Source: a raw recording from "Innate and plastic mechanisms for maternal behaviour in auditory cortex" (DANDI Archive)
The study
Mouse pups away from the nest emit ultrasonic distress calls, and virgin females can learn to retrieve them while co-housed with a mother and litter. The authors imaged calcium in excitatory or inhibitory neurons of female auditory cortex during pure tones, recorded pup calls and tempo-morphed calls, to ask how much of the cortex's sensitivity to pup calls is innate and how experience with pups and oxytocin shape it.

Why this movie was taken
It is one of many recordings made across mice, co-housing stages and sound sets. This virgin female (C57BL/6) was tested for retrieval every 12 h and imaged when she had just begun to retrieve. Pure tones in half-octave steps were played; sound times are not stored. Two-photon imaging in vivo of a calcium indicator (not named in the file) in excitatory neurons; a cell brightens as calcium rises with firing. One grey panel, about 0.26 s per frame, 59.14 s, cut from the later part of a longer recording (raw frames 856-1089 of 1450). Running mean of 3 frames (0.8 s), light smoothing, fixed contrast; no motion or bleaching correction. Scale not recorded; the picture may be rotated or mirrored. The excerpt was not chosen for its content and may be uneventful.

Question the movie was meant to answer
Which excitatory cells, if any, change in calcium signal while tones are played, and when?

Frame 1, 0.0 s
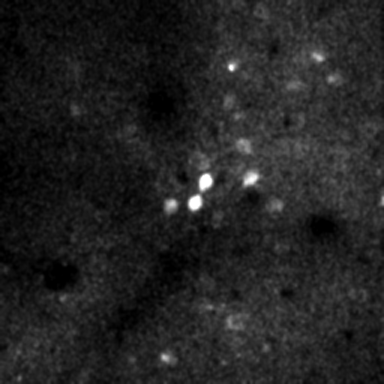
Excitatory neurons of the auditory cortex are at work here in a living virgin female that has just begun to retrieve pups. These cells receive sound-driven input from the thalamus and from one another, while local inhibition, unlabelled here, restrains their firing. When a cell spikes, calcium enters through voltage-gated channels and brightens the indicator within a fraction of a second; in general the signal then fades over about a second as calcium is pumped out and unbinds. The tones ask which cells respond to which frequencies, a reference for judging pup-call responses.

At this moment only a few somata stand out: an adjacent pair far brighter than the rest, a few moderately bright neighbours, and many faint cells, some ring-like because indicator probably stays out of the nucleus. Diffuse glow between them comes from labelled dendrites and axons, and the dark round gaps and oblique band are probably blood vessels or their shadows. Sparse firing would fit, but one frame cannot separate activity from resting brightness. The brightest pair may be firing, or may simply hold much indicator, perhaps with filled nuclei; they also saturate the display, which could hide further rises. Only change over time will tell.

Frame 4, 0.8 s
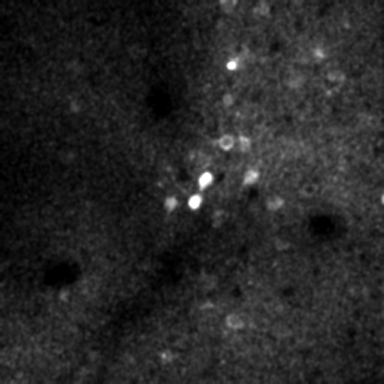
One excitatory neuron has probably just begun to fire. Just above the brightest pair, a soma that was indistinguishable from its surroundings now shows a clear ring of indicator with a dark nucleus and a short stub that is probably a dendrite. It is barely visible at 0.5 s and clear by 0.8 s, which fits calcium entering the cytoplasm during a brief spike burst. Its immediate neighbour hardly brightens, so the strong drive was selective.

The wider network is also becoming active. The diffuse glow of dendrites and axons rises by roughly a tenth from 0.5 to 0.8 s across the whole field, while the vessel gaps stay dark, and a soma at the upper edge brightens too. A tone could start this, but so could arousal or movement. The tissue itself shifts by only about a tenth of a soma's width, so the dimming of a few structures could be slight refocusing or calcium clearance, and the new ring could partly be a cell entering focus. A decay while its neighbours stay constant would favour firing. With tone times unknown, a sound response cannot be claimed.

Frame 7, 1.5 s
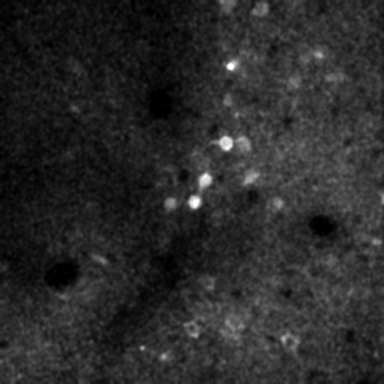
Activity rises across the whole field, and the neuron above the brightest pair peaks with it. The diffuse glow of dendrites and axons climbs by a fifth to a third by about 1.3 s and begins to ease by 1.5 s, while the vessel gaps stay dark. In visual cortex such neuropil signal pools many axons and dendrites and stays coherent over at least 200 µm (PMC5519560), so a widespread input probably arrives here; a tone, arousal or movement could supply it. The neuron's ring thickens until its dark nucleus disappears at the peak, while its touching neighbour gains less than a tenth. Selective calcium entry explains that better than refocusing, although a small shift of the plane could help fill the centre.

Lower in the tissue, two ring-shaped somata emerge at 1.3 s and sharpen by 1.5 s. They may fire in the same event, but cells sliding into view would look the same, because the tissue is still displaced by about a tenth of a soma's width. The original bright pair dims while its surroundings brighten, so both members are probably clearing calcium from earlier firing; they are no longer clipped, which makes stored indicator alone a poor explanation. A short process appears beside the left-hand vessel. No tone can be assigned.

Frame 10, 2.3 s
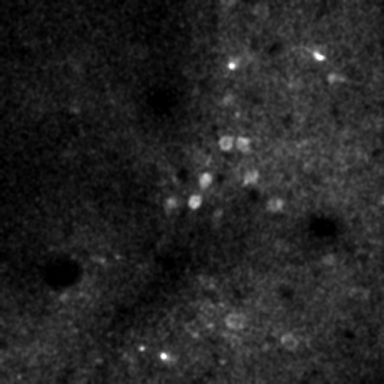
The field-wide surge ends and most recruited cells clear calcium, while another neuron starts to fire. The diffuse glow is back near its starting level by 2.3 s. The neuron above the brightest pair fades steadily from 1.5 to 2.3 s, its dark nucleus returns and its short process disappears, while the adjoining neuron stays about as bright. This is the decay I was waiting for: it loses half its gain in under a second, which fits clearance after a spike burst. The bright pair keeps dimming too, and of the lower ring-shaped cells one breaks up and another fades, as expected if they fired in the same event; slight refocusing may add to that.

Against this trend, a distant cell toward the upper right is at its lowest at 1.8 s and brightens steeply by 2.3 s, when a thin curved neurite appears in continuity with it. A soma and its neurite rising together while their neighbours dim points to a new burst, not to tissue movement. A small spot at the lower edge brightens as well, perhaps a neurite or a soma's tip. The two phases may belong to one network response or be independent, and no tone can be assigned.

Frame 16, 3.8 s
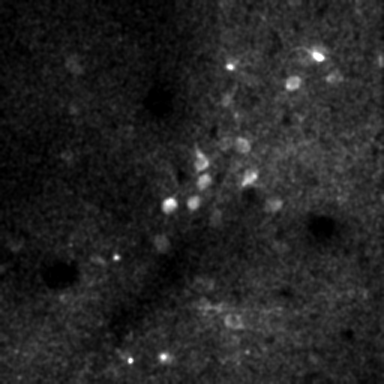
At least four excitatory neurons fire here, at different times. The upper-right cell with the curved neurite leads: it reaches near-saturation by 2.8 s and stays there through 3.8 s, its neurite shining from 2.6 s. The soma just left of the bright pair follows, rising from 2.8 s to 3.3 s and then levelling off, now outshining both members of the pair. By 3.6 s two more light up almost together: one directly above the pair, with a tapering process that is probably its apical dendrite, and one farther off, below the curved-neurite cell. Both are brighter still at 3.8 s. Rapid, selective gains beside steadier neighbours fit calcium entry during spike bursts, and the later two could share an input, perhaps a tone.

The neuron that fired near the start keeps fading almost into the background while its adjoining neighbour persists, which strengthens the case for a burst and decay. The bright pair stops dimming at about 2.8 s, well below its starting level. A lower ring disappears and small bright processes swap places. The tissue is nearly still by now, so these may be short-lived signals in neurites, though small changes in depth cannot be excluded.

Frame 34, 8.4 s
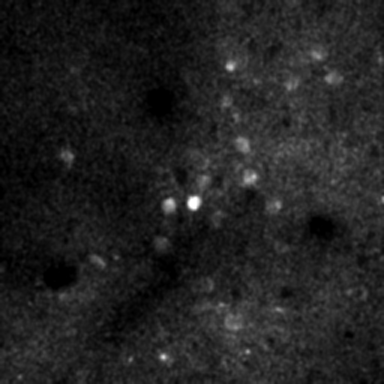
The lower neuron of the original bright pair almost certainly fires strongly here. It is unchanged at 4.6 s, saturates the display by 5.4 s, stays there through 7.7 s and only begins to fade at 8.4 s. Its upper partner does not share the jump and its left neighbour slowly dims, so the drive was cell-specific, and a focus shift is a poor explanation. A plateau longer than the usual one-second decay suggests sustained or repeated bursts, though clipping hides the true peak. This also revises my first reading: stored indicator alone cannot explain this cell's brightness.

An elongated cell or process beside the left-hand vessel rises from 4.6 s, peaks at about 5.4–6.1 s and fades by 8.4 s, a second probable calcium transient. The two neurons that rose together at 3.6 s have faded, as expected after bursts. Small bright structures elsewhere dim too, and a soma far to the left emerges only at 8.4 s; focus drift may contribute. No tone can be assigned.

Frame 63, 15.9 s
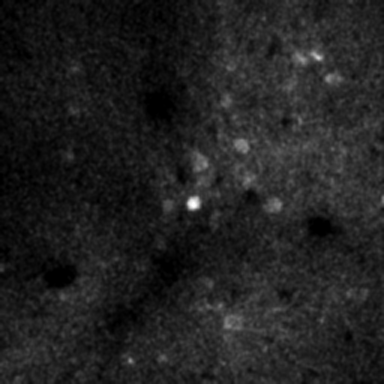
Excitatory neurons keep firing one after another. The soma up and to the right of the brightest cell rises by 9.7 s and then fades, while the far-left soma peaks near 9 s and loses its signal by 12.3 s. Two well-separated neurons then flare in turn. The upper-right cell with the curved neurite rises first, by 11.3 s, repeating its earlier burst; the one above the original pair, with its probable apical dendrite, follows about 0.6 s later and peaks at 12.3 s. Most neighbours barely change and the vessel gaps hold, so spike bursts explain this better than focus. Both decay over the next few seconds. Another soma, beside the one with the neurite, joins at about 12.6–13 s.

The brightest neuron declines to a modest level by 12.3 s, saturates again by 13 s and then decays, which confirms separate bursts. It again follows the neuron with the apical dendrite, as it did earlier, but now by about 0.7 s where the first delay was about 1.3 s. That order could reflect a recurring input, perhaps a tone, or chance; two repeats with unequal delays cannot decide.

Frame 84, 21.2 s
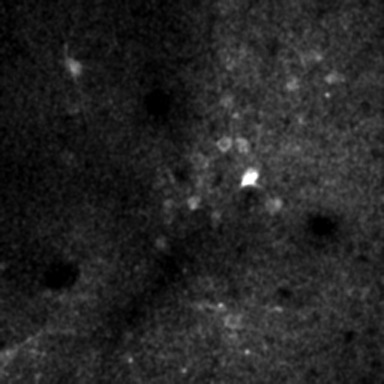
A new excitatory neuron takes over as the strongest firer. The soma beside the small dark gap, right of the previously brightest cell, is faint at 15.9 s, saturates the display by 16.9 s, declines through 19.5 s and saturates again at 20.5 s. Decay followed by a second rise means at least two spike bursts, about 3–4 s apart. Nearby somata do not share these jumps, so movement is a poor explanation.

The previously brightest neuron decays throughout. The cell above it brightens modestly at 18.4 s, but no new burst follows below, which weakens the recurring order I proposed. The top-right pair fades, while a soma below them rises slowly to about 19.5 s.

A far-left soma lights up briefly at 16.9 s and again at 21.2 s, now with thin dendrites above and below; lower-left fibres appear at both times. Shared drive or a focus shift could explain this, as could either explain the ring-shaped cell emerging at 21.2 s. The repeated bursts could follow tones or be spontaneous.

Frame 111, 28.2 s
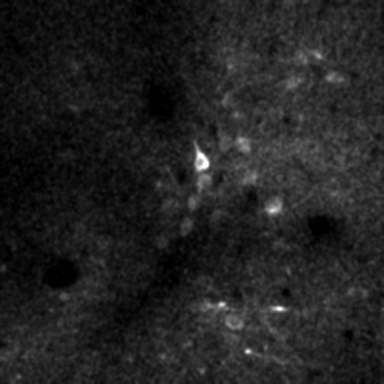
Firing passes to other excitatory neurons, and at 28.2 s one fires strongly again. The neuron with the probable apical dendrite, apparently the one that flared at 3.6 and 12.3 s, is near background at 27.1 s and now shines through soma and dendrite. Its nucleus stays darker, as expected if calcium has just entered the cytoplasm. Several short processes in the lower tissue brighten with it, perhaps through shared input. Its unequal intervals show no simple rhythm.

The previously dominant neuron fades throughout without a third burst. The round soma above it, apparently the one that fired near the start, peaks near 22.3 s and is almost gone by 25.9 s, while its adjoining neighbour persists. Its burst comes just as the diffuse glow of dendrites and axons rises by about a tenth across the field, at about 21.8 s, as happened in its first burst; a similar rise near 26.9 s brings it only a weak gain. The soma below and to the right fires twice, at about 22.8 and 27.4 s, with fine branches beside it the first time, and a faint soma just below the original pair brightens at the same two moments, so those two may share an input. The curved-neurite cell flares at 24.6 s, then decays. The tissue is nearly still, so spike bursts are the better explanation; no tone can be assigned.

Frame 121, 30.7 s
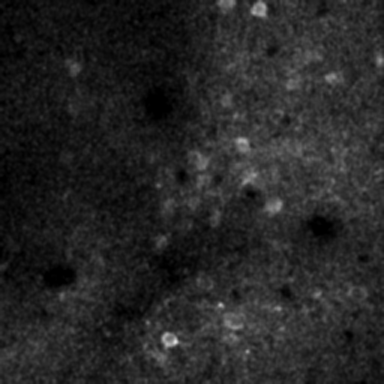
The neuron with the probable apical dendrite stops its burst and clears calcium: its soma fades from 28.2 to 30.7 s, fastest at first, and the dendrite is lost by about 30.0 s. Meanwhile the far-left neuron probably fires a third time. Near background at 28.2 s, it shines by 28.7 s, with thin dendrites visible by 28.9 s, then decays over about two seconds. Its return at one place with similar dendrites favours repeated bursts.

The short lower processes stay bright through 28.9 s and fade by 30.0 s while the ring-shaped soma beside them persists, which supports calcium transients over a wholesale focus shift. Focus still matters: a slanted streak emerges near the formerly dominant neuron by 29.4 s.

Between 30.2 and 30.7 s, widely spaced somata light up nearly together: a lower ring-shaped cell and two at the upper edge. The abrupt onset and the ring cell's dark nucleus fit new bursts, possibly from shared input. A tone could do this, but so could spontaneous activity.

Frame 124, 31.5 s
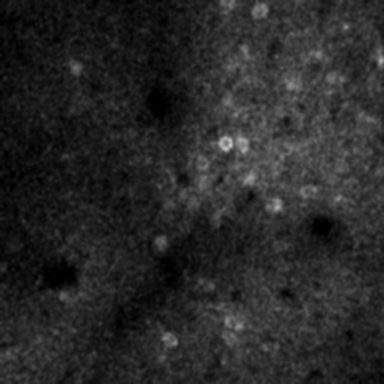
One excitatory neuron has probably just begun a new burst as activity rises across the field. Its soma is indistinguishable from background at 31.0 s, a faint ring at 31.2 s and the brightest cell in view by 31.5 s. Its position, beside the neighbour that stays lit, suggests it is the neuron that rose near the start and peaked again near 22.3 s. The dark nucleus inside a bright rim fits calcium rising first in the cytoplasm, and the touching neighbour changes far less, so the strong drive is selective. The diffuse glow of dendrites and axons around it climbs by about a fifth from 30.2 to 31.5 s, while the vessel gaps stay dark, which repeats the pairing seen in its first burst.

The somata that lit up together by 30.7 s are already losing signal. The lower ring-shaped cell and the brighter upper-edge cell both peak at 31.0 s, then drop at the rate seen after other bursts, while the tissue hardly moves, so calcium clearance is the better explanation. Their onset within one frame of each other, as the glow begins to rise, favours a shared input, perhaps a tone, arousal or movement. A faint ring emerging beyond the formerly dominant neuron remains ambiguous.

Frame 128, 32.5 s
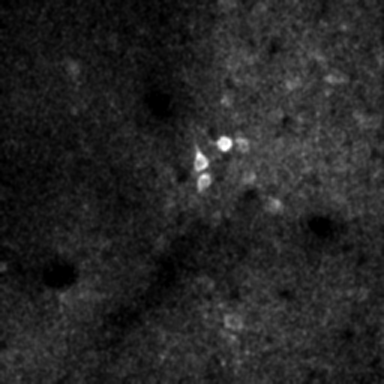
The event now involves at least three excitatory neurons, one leading the other two, as the field-wide surge peaks and passes. The diffuse glow of dendrites and axons is highest at about 31.8 s and falls back most of the way by 32.5 s. The round soma that began firing keeps gaining calcium: its dark nucleus is lost by 32.0 s as the cell saturates the display, and thin processes stand out beside it by 32.3 s, while its adjoining neighbour stays modest. The ring-to-filled change repeats its first burst, and this time the tissue hardly moves, so a strong rise alone can hide the nucleus.

The neuron with the probable apical dendrite rises at 32.3 s and is bright through soma and dendrite by 32.5 s. The cell just below brightens with it to within a frame. By position this is the upper member of the original bright pair, which had sunk to near background, so its early brightness probably also came from firing and not from stored indicator alone. Both follow the round soma by nearly a second. Their dark-centred somata fit new bursts, probably from shared local or sound-driven input, though no tone can be assigned.

The upper-edge cell and several scattered somata fade, and one lower ring disappears while its neighbour persists, as calcium clears.

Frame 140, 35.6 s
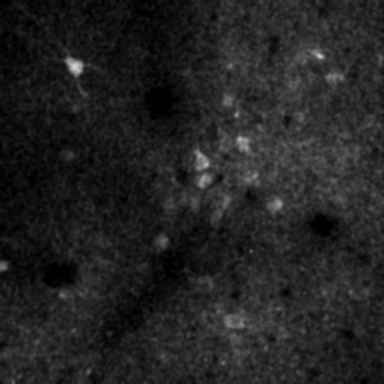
The three-neuron burst ends as firing passes to other excitatory cells. The neuron with the probable apical dendrite and the cell just below it peak together at 33.0 s, their dark nuclei lost, then fade in parallel to a modest level by 35.1 s. The round soma above them is already dimming at 33.0 s and almost gone by 35.1 s, while its adjoining neighbour persists. Its earlier rise and fall fit separate bursts with staggered onsets, with calcium then cleared from each cell.

The top-right cell flares at 33.0 s, peaks with its curved neurite at 33.5 s and decays slowly. The soma beside the small dark gap rises only modestly, around 34.1–34.6 s, perhaps a weaker burst. A soma at the edge of the oblique band also emerges then, though a focus shift could do this.

The far-left neuron is faint until 34.6 s, rises by 35.1 s and shines through soma and dendrites at 35.6 s. This is at least its fourth probable burst, at uneven intervals, so a fixed rhythm is unlikely; tone-driven and spontaneous firing both remain possible.

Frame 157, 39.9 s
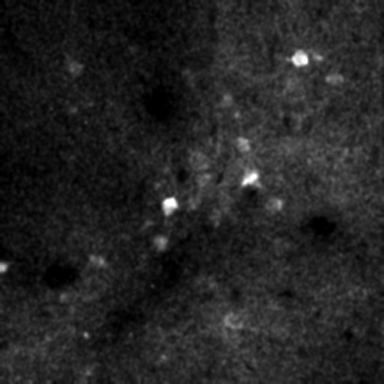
Three well-separated excitatory neurons fire strongly almost together, ending a lull in which most active cells were only clearing calcium. The soma beside the small dark gap, a soma at the left of the central cluster and one beside the top-right cell with the curved neurite are all modest or faint at 39.2 s and very bright by 39.9 s. Their neighbours and the lower ring-shaped cell barely change, so spike bursts explain this better than refocusing. A shared input, perhaps a tone, could recruit scattered cells this way, but chance or spontaneous network activity remains possible.

Before that, the far-left neuron loses its dendrites by 36.4 s and takes about four seconds to fade, slower than the usual decay, perhaps because some spiking continues. The neuron with the probable apical dendrite and the cell below it also sink. A cell at the left edge peaks around 37.9–38.4 s, and an elongated cell or process beside the lower-left vessel flares at 39.2 s, then fades, so those two did not share the later onset.

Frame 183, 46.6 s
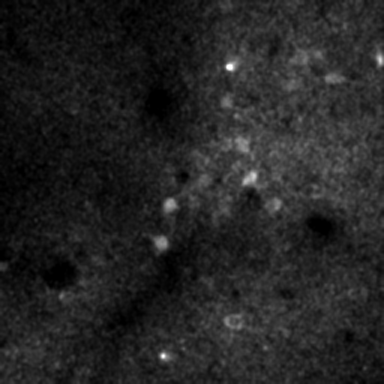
The synchronous burst ends as each excitatory neuron clears calcium at its own pace. The top-right soma dims by 41.0 s while the cell beside it flares and then fades. The soma beside the small dark gap stays bright to 41.0 s, then drops quickly. The left-central soma declines more slowly and rises modestly again at 45.6 s, perhaps a weak second burst. The elongated cell or process beside the lower-left vessel brightens again at 41.0 s, so its earlier fade did not end its activity.

After a quiet stretch, a compact structure near the upper edge lights up by 44.3 s, saturates at 45.6 s and is still bright at 46.6 s. It is smaller than the somata, so it is probably a dendrite crossing the plane, or a soma's tip, loaded with calcium by spiking.

By 46.6 s a similar lower spot, a right-edge structure and the soma at the oblique band's edge brighten together. The ring-shaped cell stays steady, which favours firing, perhaps from shared input, though slight refocusing could contribute; no tone can be assigned.

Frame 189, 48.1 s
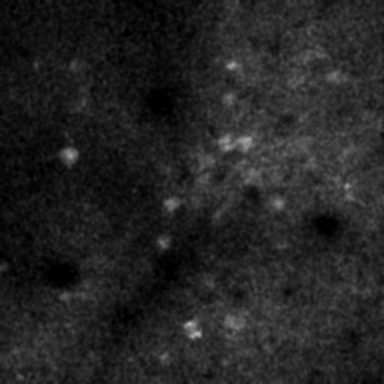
Three well-separated excitatory neurons probably fire in sequence, during another field-wide rise. The round soma beside its persistent neighbour shows a dark-centred ring by 46.9 s, fills and saturates at 47.1–47.4 s, and has lost most of its signal by 48.1 s. The diffuse glow of dendrites and axons rises by about 15 per cent to a peak at the same moment, as it did in this cell's earlier bursts, so the cell probably shares the input that drives the surge. Its neighbour barely changes until a slight late gain, so selective calcium entry still fits best.

A lower cell with short branching processes is faint at 47.1 s, bright by 47.4 s, and keeps its soma signal after the processes fade. It lies where a ring-shaped cell appeared during the first surge, near 1.5 s. A far-left soma follows at 47.9 s and is brighter still at 48.1 s. This is the lower of two far-left cells, apparently the one seen at 8.4 s, and not the one whose dendrites shone at 28.9 and 35.6 s. These staggered onsets could be successive recruitment or independent firing.

The cells active at 46.6 s, including the compact upper structure and the band-edge soma, meanwhile clear calcium. The tissue also shifts by about a tenth of a soma's width, and the steady ring-shaped cell blurs and loses its dark centre at 47.1 s without much gain, so refocusing may contribute to the glow and to the branched cell's appearance. No tone can be assigned.

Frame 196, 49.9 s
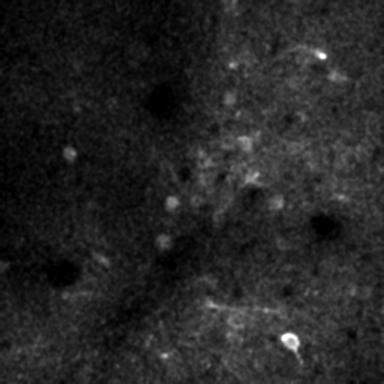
An excitatory neuron that has been quiet for some time now fires strongly, together with the distant upper-right cell. The soma, in the lower tissue to the right of the steady ring-shaped cell, is barely traceable at 49.2 s, a clear ring by 49.4 s and saturating by 49.9 s, with a tapering process that is probably a dendrite. Its nucleus stays darker, as expected early in a burst. Fainter rings stood at this same place near 1.5 and 18.2 s, the second with the same process, so it is probably a sparsely firing cell and not one firing for the first time. The upper-right cell and its curved neurite rise within the same frame, repeating their earlier flares. A shared input could recruit both, but chance remains possible.

A long, thin neurite lights up above the ring-shaped cell from 49.7 s; its parent soma cannot be identified. The tissue is displaced in this interval by up to about a quarter of a soma's width, most at 48.6 s, and the ring cell regains its dark centre from 49.2 s, so a change of plane may help reveal such structures. The soma's continuing steep gain still favours firing.

Meanwhile the lower far-left neuron peaks at about 48.4–48.6 s and clears calcium. The branched lower cell and the round soma beside its persistent neighbour also fade. No tone can be assigned.

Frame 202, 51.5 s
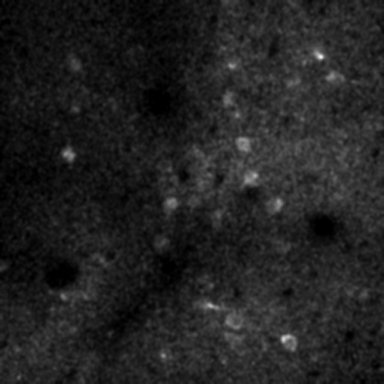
The paired burst ends, and both neurons clear calcium. The lower soma stays saturated to about 50.2 s, then falls steadily to a modest ring by 51.5 s, its probable dendrite gone by about 50.7 s. The upper-right cell dims over the same second and its curved neurite is lost. A cell that fades in place while its dark nucleus persists supports a real spike burst over a focus shift.

The long neurite runs slightly later: its far end widens into a bright wedge, strongest at 50.4–50.7 s, before the thin shaft fades. I said its parent could not be identified; the wedge is probably the dendrite's thick base or the tip of a soma just outside the plane, so this is likely a third neuron firing.

The two far-left neurons rise together. The upper one, apparently the cell that fired at 16.9, 21.2, 28.7 and 35.6 s, appears by 50.4 s, peaks weakly near 50.9 s and fades; the lower one, which had been clearing calcium, brightens again to a second peak at the same moment. A shared input is possible, but the tissue is sliding back toward its earlier position in this second, so refocusing could lift both. The band-edge soma dims while the ring-shaped cell blurs and then sharpens. No tone can be assigned.

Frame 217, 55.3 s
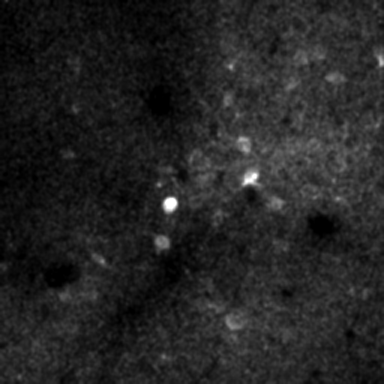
The left-central excitatory neuron, apparently the one that fired at 39.9 s, bursts again and much more strongly than in its weak rise at 45.6 s. It is modest at 52.2 s, saturates by 52.7 s and stays there through 55.3 s. The steady ring-shaped cell barely changes, so refocusing is a poor explanation. The plateau suggests repeated spiking, though clipping could hide an early decay from a very high peak.

At 55.3 s three more sites brighten together: the soma beside the small dark gap, the band-edge soma and a right-edge structure. The gap soma had been dimming until 54.8 s, so this is probably a fresh burst. It and the left-central neuron rose together at 39.9 s but now start over two seconds apart, which weakens the case for a fixed shared drive.

The lower soma that fired at 49.9 s is nearly lost by 52.2 s, and the far-left neuron keeps clearing calcium. Two top-right somata emerge only weakly around 54.0 s, and a thin neurite comes and goes; focus could explain both. No tone can be assigned.

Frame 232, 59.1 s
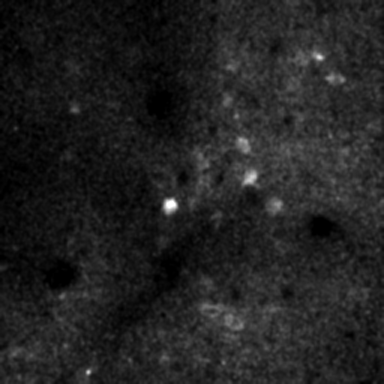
The soma beside the small dark gap completes a new burst: it saturates with short processes at 55.8 s, then clears calcium steadily through 59.1 s, confirming the fresh onset I suspected. The left-central neuron stays near saturation for about six seconds and only looks slightly dimmer at 59.1 s, so it probably kept spiking. Their different time courses further weaken a shared drive. The band-edge soma fades almost to background by 57.9 s, and the right-edge structure is gone by 56.6 s.

The upper-right cell fires again: at the place where the curved neurite has repeatedly joined it, its body brightens from 56.3 s, peaks near 57 s and stays raised to the end. This burst is weaker than before, and the neurite barely shows. The neuron with the probable apical dendrite and the soma to the right of the original pair also rise modestly near 58.2 s. Tiny lower-left spots flare at 57.3 s and, elsewhere, at 59.1 s, perhaps neurites. Beside the steady ring-shaped cell, faint signal returns where the long neurite ended in a wedge, so that process may be weakly active again, although a slight refocus cannot be excluded.

Overall, a sparse, changing set of excitatory neurons fired in selective bursts; without tone times, none can be called sound-driven.

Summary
Excitatory neurons of auditory cortex fire when thalamic and local excitation outweigh inhibition. Spikes admit calcium, the indicator brightens, and clearance then dims it. Over this minute a small, changing set of cells took turns bursting, on top of several brief rises of the diffuse dendrite and axon signal across the field. In awake rat auditory cortex, too, fewer than 5 per cent of neurons fire at high rates at any instant (PMC2214813).

The original bright pair dimmed from the start. The lower neuron fired again at 5.4 and 13 s and then faded to background; the upper one stayed low until about 33 s, when it fired together with the neuron above it, which has the probable apical dendrite. The round soma beside a steady neighbour fired at 1.3, 22.3, 32 and 47.4 s. The soma by the small dark gap burst at 16.9 and 20.5 s and again later. Three scattered neurons rose together by 39.9 s, and a rarely active lower neuron fired strongly at 49.9 s. The left-central neuron stayed near saturation from 52.7 s to the end. Two far-left neurons, one above the other, fired at different times. The tissue moved little except near the start and around 47–51 s, when it shifted by up to a quarter of a soma's width.

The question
The movie answers this partly. It shows which cells change and when, but not whether tones caused it. The clearest changes are in the lower pair neuron (5.4–8.4 and 13 s), the curved-neurite cell (2.3–5, 12, 24.6, 33.5, 40.7 and 50 s), the apical-dendrite neuron (4.1, 12.3, 18.2, 28.4 and 33 s), the gap soma (10, 16.9, 20.5, 39.9 and 55.8 s), the round soma (times above), the lower neuron (49.4–51.5 s), the upper far-left neuron (16.6, 21.2, 28.9 and 35.6 s) and the left-central neuron (3.3, 39.9 and 52.7–59.1 s). Steady neighbours and a mostly still field make refocusing a poor explanation for most of these. Weaker candidates include the compact upper and lower spots. They often brighten together, which a shared focus change could cause, but near the start one peaks at 0.8 s and the other at 2.8 s. Sound times are missing, so no cell can be called tone-responsive or tone-suppressed.

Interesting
1. The left-central neuron stays bright for about six seconds, far longer than most transients, which lose half their gain in about a second. It could be spiking persistently, or clearing an unusually large calcium load. I am fairly sure of the duration but unsure of the cause, because the display clips. Unclipped traces with targeted electrical recording would decide.

2. Three distant neurons rise within about a tenth of a second of each other near 39.6 s, yet the left-central and gap somata start over two seconds apart near 53–55 s. This could mean a flexible ensemble joined by occasional common input, or coincidence. Confidence is low. Motion-corrected correlations, compared with time-shuffled traces, silence and repeated tones, would test it.

3. The diffuse signal rises by roughly 10 to 30 per cent at about 1.3, 21.8, 26.9, 31.8 and 47.4 s, and the round soma fires at four of these and gains weakly at the other, while its touching neighbour changes far less. The two signals correlate at 0.61, more than when one is shifted in time. The round cell may sample a field-wide input, from tones, arousal or movement, that its neighbour does not pass on as spikes. Population events occur both in silence and during sound in mouse auditory cortex (PMC9534770), so the surges need not be sound-driven; movement accompanied the first and last, but hardly the others. The coincidence is clear and the cause uncertain. Sound times, running and pupil records, and tuning curves for both cells would separate these.

